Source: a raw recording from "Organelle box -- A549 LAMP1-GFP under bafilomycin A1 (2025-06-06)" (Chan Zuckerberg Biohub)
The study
Live, uninfected A549 human lung adenocarcinoma cells, endogenously GFP-tagged at LAMP1 (a lysosome marker), were given bafilomycin A1 (5 or 50 nM), which blocks lysosomal acidification, or the vehicle DMSO, and imaged four times starting about 3 h or 20 h after treatment. Nine fields were filmed per condition.

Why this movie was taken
It is one field of the vehicle control, well 04, given DMSO 3 h before the first frame. Top left: LAMP1-GFP. Top right: brightfield, one plane. Bottom left: nuclear stain. Bottom right: merge, GFP green and nuclei magenta. Only 4 frames, at 3, 4.65, 5.65 and 6.65 h after treatment; cells can move, divide or detach unseen between them. Spinning-disk confocal, 0.349 µm per pixel. GFP is a maximum projection that may not span the cells' whole depth. Fluorescence is reduced in size and shown at gamma 0.7 with fixed contrast; the brightest parts can saturate. Bleaching, drift and focus are not corrected. Fields of one well may overlap and are not independent replicates.

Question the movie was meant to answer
In cells given vehicle only, what are the brightness, size and distribution of the LAMP1-GFP signal, and do they or the cells change between 3 and 6.65 h?

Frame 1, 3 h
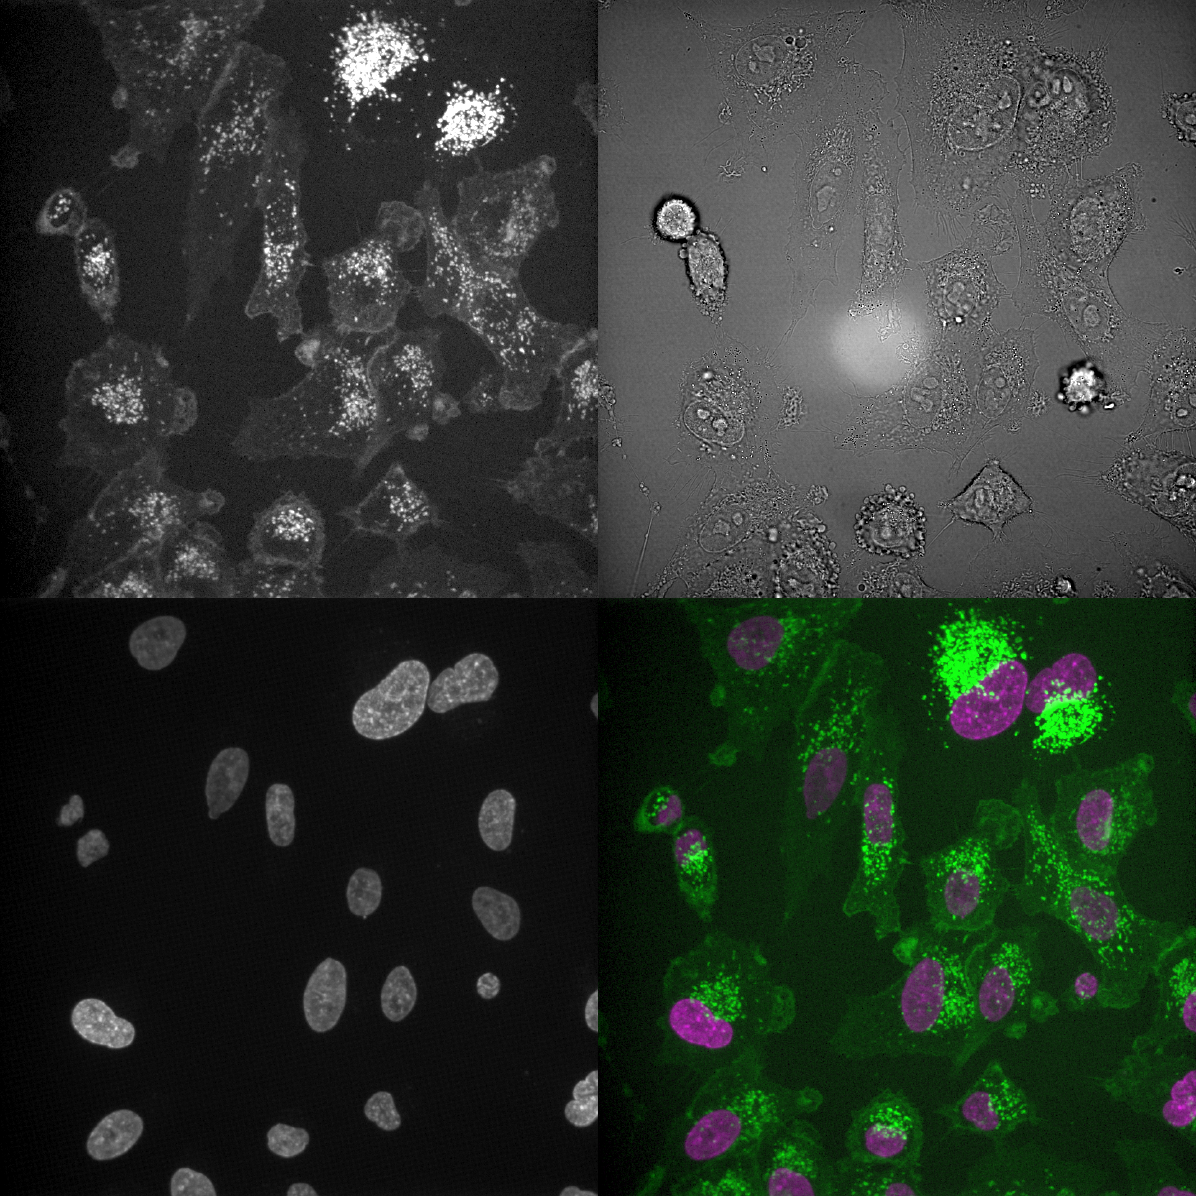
These A549 lung carcinoma cells carry GFP on their own LAMP1, a heavily glycosylated protein of the late endosome and lysosome membrane, so each punctum reports one such organelle or a tight cluster. Lysosomes normally degrade endocytosed and autophagic cargo with acid hydrolases, in a lumen acidified by the V-ATPase, the pump bafilomycin blocks. Here the cells received only DMSO, so the pump should be working, and the field provides the baseline. LAMP1-GFP shows where lysosomes are and how much LAMP1 they carry, not their pH.

At 3 h most cells are spread and sparse, with smooth oval nuclei, and their margins are active: several carry fringes of small blebs, and others end in ruffled, GFP-positive patches. Lysosomes mostly gather in a cap on one side of the nucleus, probably around the microtubule-organizing centre where dynein would bring them [PMC9452499], while fewer lie outward. In elongated cells they string along the long axis. Faint GFP outlining cell edges suggests a little LAMP1 at the plasma membrane.

The population is uneven. Two neighbours, with nuclei about twice the usual area, hold densely packed lysosomes so bright that they saturate, yet show no such edge signal. Polyploidy or senescence could explain them, but clonal variation in expression is also possible. One rounded, blebbing cell with a small compact nucleus and little GFP is probably dying, so some loss already exists without drug. A second rounded, refractile cell is different: it keeps lysosomes and touches a narrow, thick partner, as if the two are just settling or dividing.

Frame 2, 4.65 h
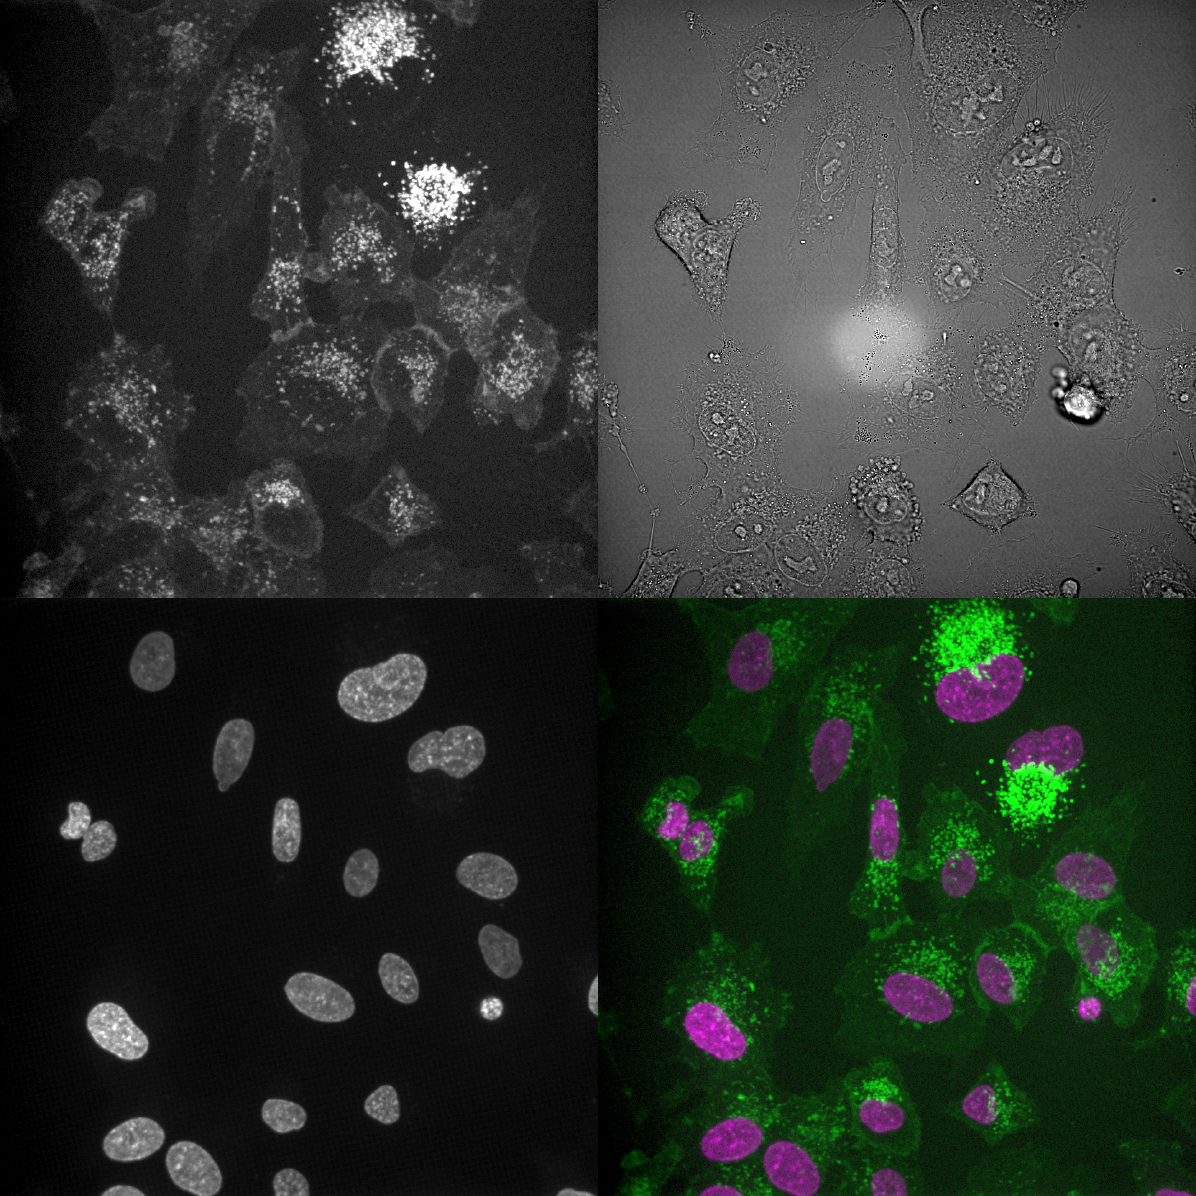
The vehicle-treated population stays motile, nuclei shifting at a median net rate of about 4 µm/h, and its lysosomes are carried and rearranged as the cells change shape. The two LAMP1-rich cells have drawn apart, one nucleus moving roughly 25 µm, yet each keeps its dense cap against one side of its large nucleus, as expected if microtubules and dynein hold lysosomes near the organizing centre. In a central cell, the nucleus and cap have both turned. An elongated cell has become more compact, bringing its strung-out lysosomes around the nucleus, while the cap of a cell on the opposite side of the field has loosened outward. With no common direction, this looks like ordinary migration rather than a shared response.

A refractile rounded cell and its narrow partner have flattened and put out ruffled edges, with their small nuclei broadened and side by side. They could be daughters re-spreading after mitosis, but no division was seen. The blebbing cell stays rounded; its nucleus has brightened far more than its neighbours' and looks clumpier without shrinking, which supports death, and a neighbour now touches it. Puncta in ordinary cells are about a quarter dimmer, which bleaching or focus could explain, while most nuclei take on slightly more stain.

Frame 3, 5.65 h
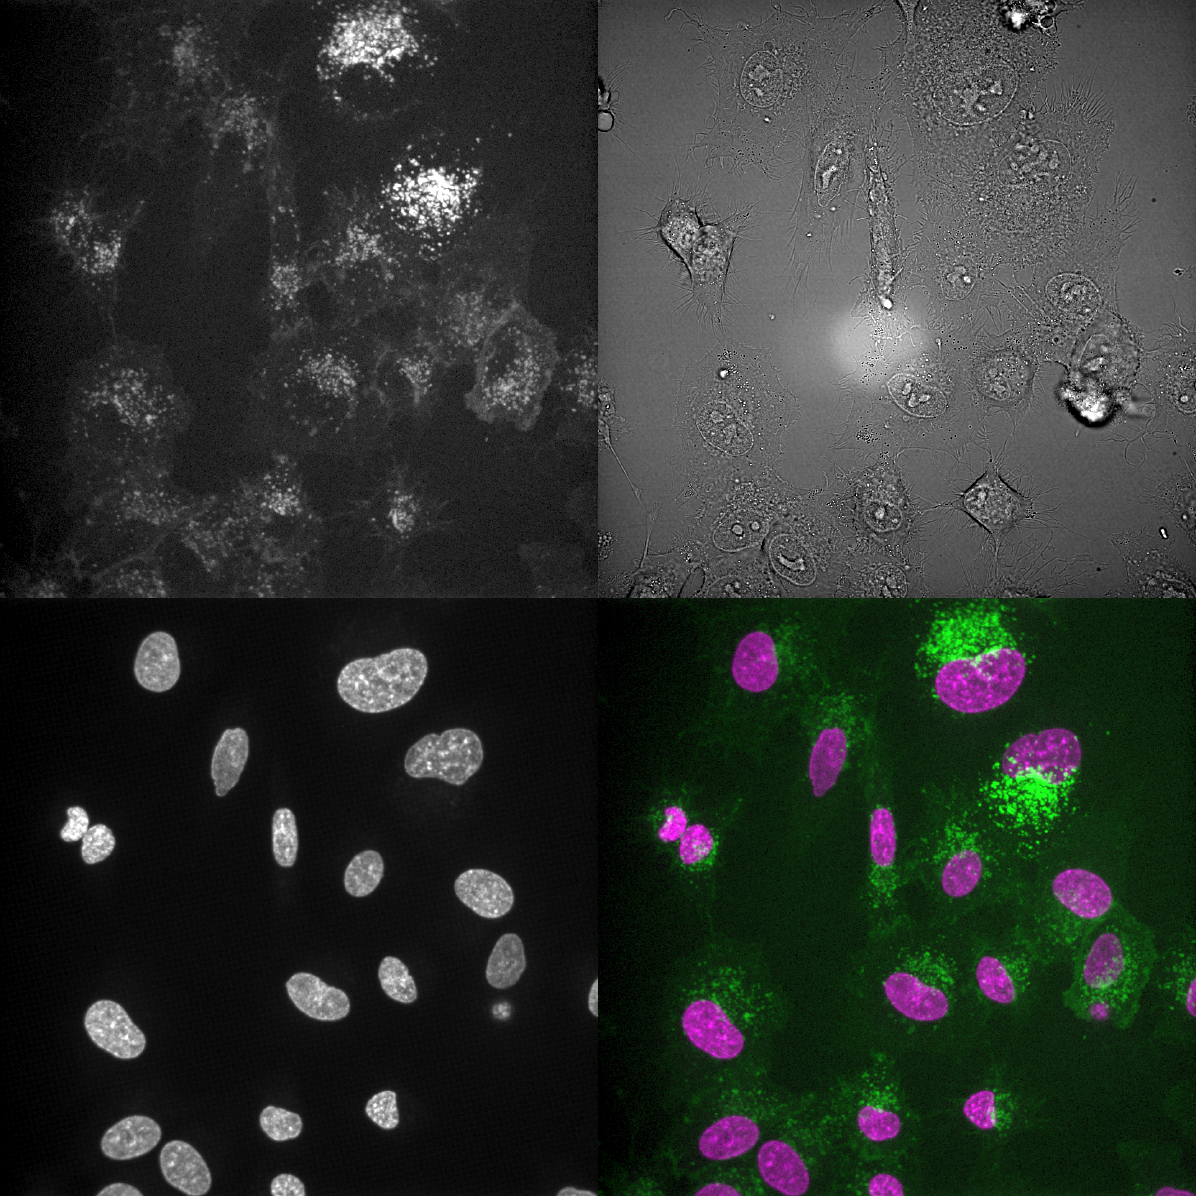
The cells now switch from active margins to retracted, quiet ones. Blebs and GFP-positive ruffles have largely gone, and thin fibres, probably retraction fibres still anchored to the substrate, fringe cells across the field, while net nuclear movement drops to about 1.4 µm/h. Loss of protrusion with continued actomyosin tension would do this. The small cell with the triangular nucleus draws its edges in between its anchored corners, and the elongated cell narrows to a rod. The bleb-covered cell instead loses its blebs and flattens, so this is not simple rounding. The paired cells lie as before but trail fibres like the rest, which says nothing about whether they are daughters. Handling, light or dye stress could cause the change.

LAMP1-GFP puncta lose roughly another quarter of their brightness in ordinary cells. The cell touching the dying one keeps its visible outline, but its puncta fade by the same fraction, as bleaching would predict; lysosome loss cannot be inferred. Caps persist, although the lower LAMP1-rich cell's looks looser. A central nucleus is now notched facing its lysosomes. Most nuclei take on about 1.6 times more stain, while two that were already bright hardly change, which suggests dye still accumulating toward a plateau more than a focus shift alone. The dying cell's nuclear signal has faded, consistent with breakdown or with leaving the focal plane. A refractile, blebbed body now lies over the upper margin of the other LAMP1-rich cell, perhaps a second dying cell.

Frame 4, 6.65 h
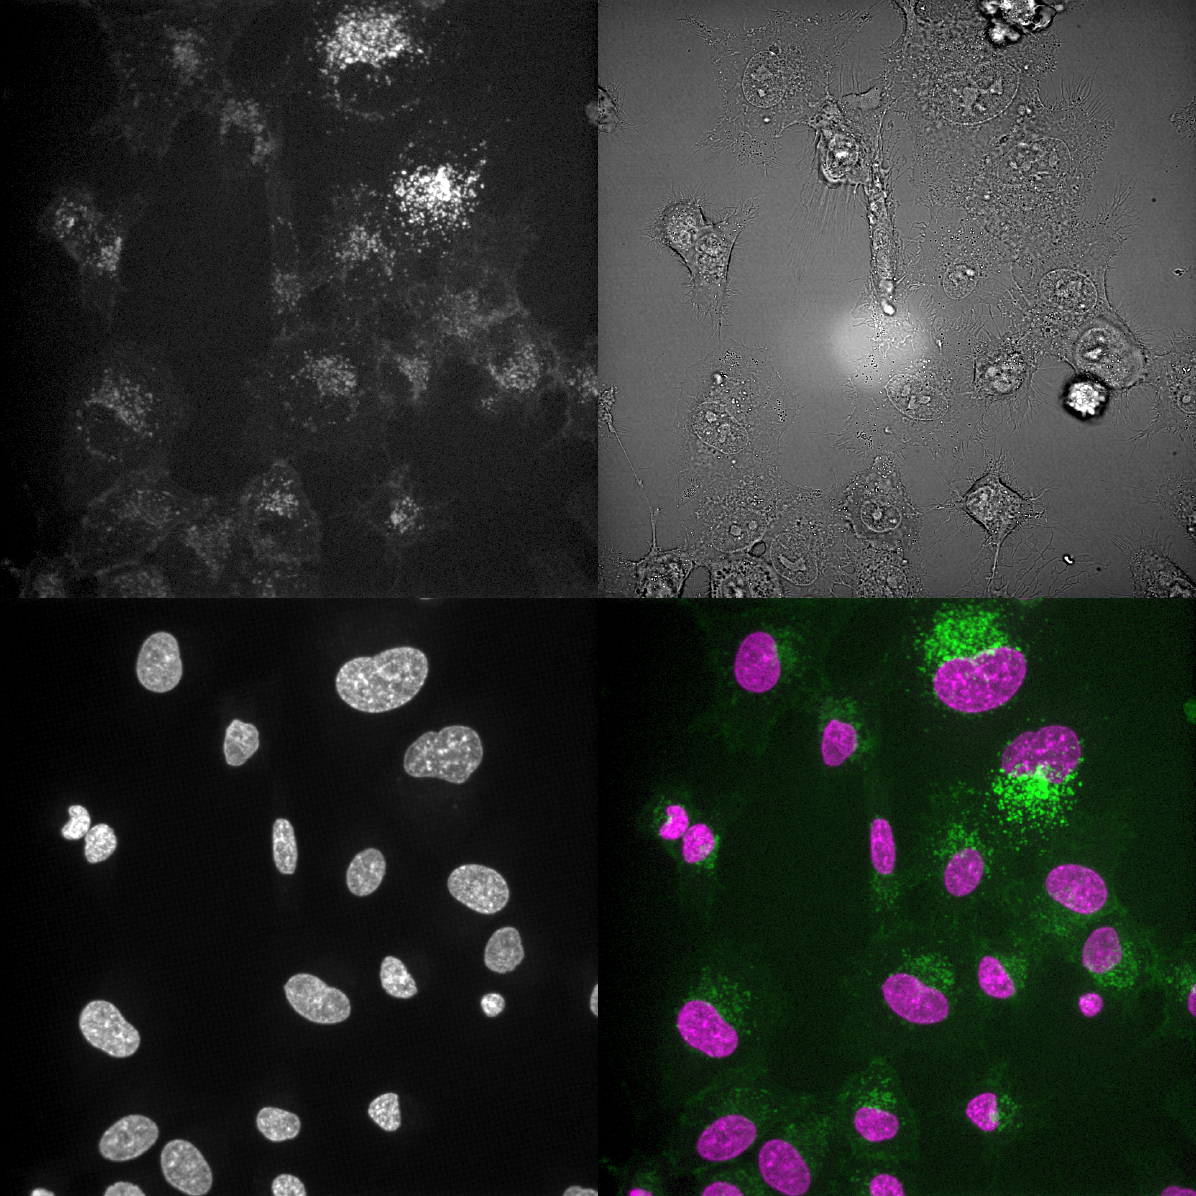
The cells stay almost stationary, nuclei moving about 1.3 µm/h, while contraction spreads to new ones. A slender cell near the top has shortened against its rod-shaped neighbour, leaving retraction fibres; its nucleus has lost about a quarter of its area and is creased, as expected when a rounding cell relaxes nuclear tension, and its lysosomes cluster beside it. A small cell near the centre has drawn in further over its fibres, but the pair looks slightly flatter again, so the contraction seems at least partly reversible.

The dying cell is now a refractile ball with a compact, bright nucleus. Its earlier dimming was therefore more likely a focal or positional effect than DNA breakdown. The neighbour it touched has rounded its margin, wrinkled its nucleus and gathered its lysosomes to one side of it. The refractile body at the upper edge of the field has grown, so probable cell loss is no longer confined to one place.

That neighbour has also lost its bright LAMP1-GFP outline. Puncta in ordinary cells fade by about another quarter, to some 40% of their 3 h contrast. A similar fraction lost at each visit, although the first gap was longer, fits bleaching by the exposures themselves, though focus or real LAMP1 change remains possible. Nuclear stain, by contrast, has nearly levelled off. Perinuclear caps persist without obvious lysosome swelling, so this vehicle baseline changes more in cell shape and signal brightness than in lysosome organization.

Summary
LAMP1-GFP marks late endosomes and lysosomes, which motors carry along microtubules. Dynein probably gathers them near the organizing centre, forming the caps beside most nuclei. With only DMSO, the V-ATPase should keep their lumens acidic, though GFP does not report pH. At 3 h most cells were spread, with blebbing or ruffling margins and caps or lysosomes strung along their long axis. Two large-nucleus cells carried far more LAMP1, and one blebbing cell was probably dying. By 4.65 h cells had migrated, nuclei had turned, and caps had moved with them. A rounded cell and its partner had flattened. By 5.65 h nuclei had slowed from about 4 to 1.4 µm/h, and blebs and ruffles had given way to probable retraction fibres. By 6.65 h a slender cell had contracted with a creased nucleus, while the pair looked slightly flatter. GFP faded by about a quarter at each visit. The caps persisted throughout, so lysosome organization outlasted changes in cell shape and motility.

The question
Partly answered. At 3 h lysosomes are small puncta, mostly perinuclear, with modest brightness in most cells and saturation in two. Distribution changes little by 6.65 h beyond the rearrangements of moving or contracting cells, and no swelling is evident, although dimming and crowding limit size judgement. Puncta contrast in ordinary cells falls steadily to about 40% of its 3 h value, in similar steps despite unequal gaps, and the cell-edge signal fades too. Two other fields of this well, a 5 nM bafilomycin field and a vehicle field started at 20 h fade as well, the last one faster. This favours bleaching by the imaging over an effect of DMSO time, though focus and real LAMP1 change are not excluded. The cells change too: they migrate before 4.65 h, then slow, lose protrusions and some contract. The other 3 h fields, with or without 5 nM drug, slow similarly, and closer views of one of each show blebs and ruffles giving way to fibres, so later time points are not an undisturbed baseline.

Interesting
First, cells lose blebs, ruffles and motility as GFP fades, while nuclear stain rises, most in dim nuclei, and then nearly levels off. The stain is not named; if it is Hoechst-like, uneven uptake would fit the variable ABCG2 efflux known in A549 cells [PMC5113006]. Strong blue light slows PC3 cells [PMC8718804], so light or dye stress is plausible, and in the 20 h vehicle field many cells rounded up and probably died by the third visit. I am fairly sure of the slowing, unsure of the cause. Compare unstained cells, reduced exposure and fields imaged only at 6.65 h, with focus stacks.

Second, the two LAMP1-rich cells have nuclei about twice the usual area, and indented, but lack the diffuse edge GFP of their neighbours. Polyploidy or senescence with an expanded lysosomal system is plausible, although surface LAMP1 rises in senescent cells elsewhere [PMC12419843]; clonal differences in tagging would also fit. The association is clear, but two cells cannot establish it. Measure DNA content, senescence-associated β-galactosidase and p21 alongside LAMP1 antibody staining, checking GFP copy number and whether the edge signal is LAMP1 at all.

Third, some nuclei are notched facing their lysosome cap, notably two central cells from 5.65 h and the upper LAMP1-rich cell. Forces from the organizing centre might indent the nucleus, or lysosomes may simply fill the hollow; my confidence is low. Image centrosomes, microtubules and lamin A/C in three dimensions, then disrupt dynein or microtubules.

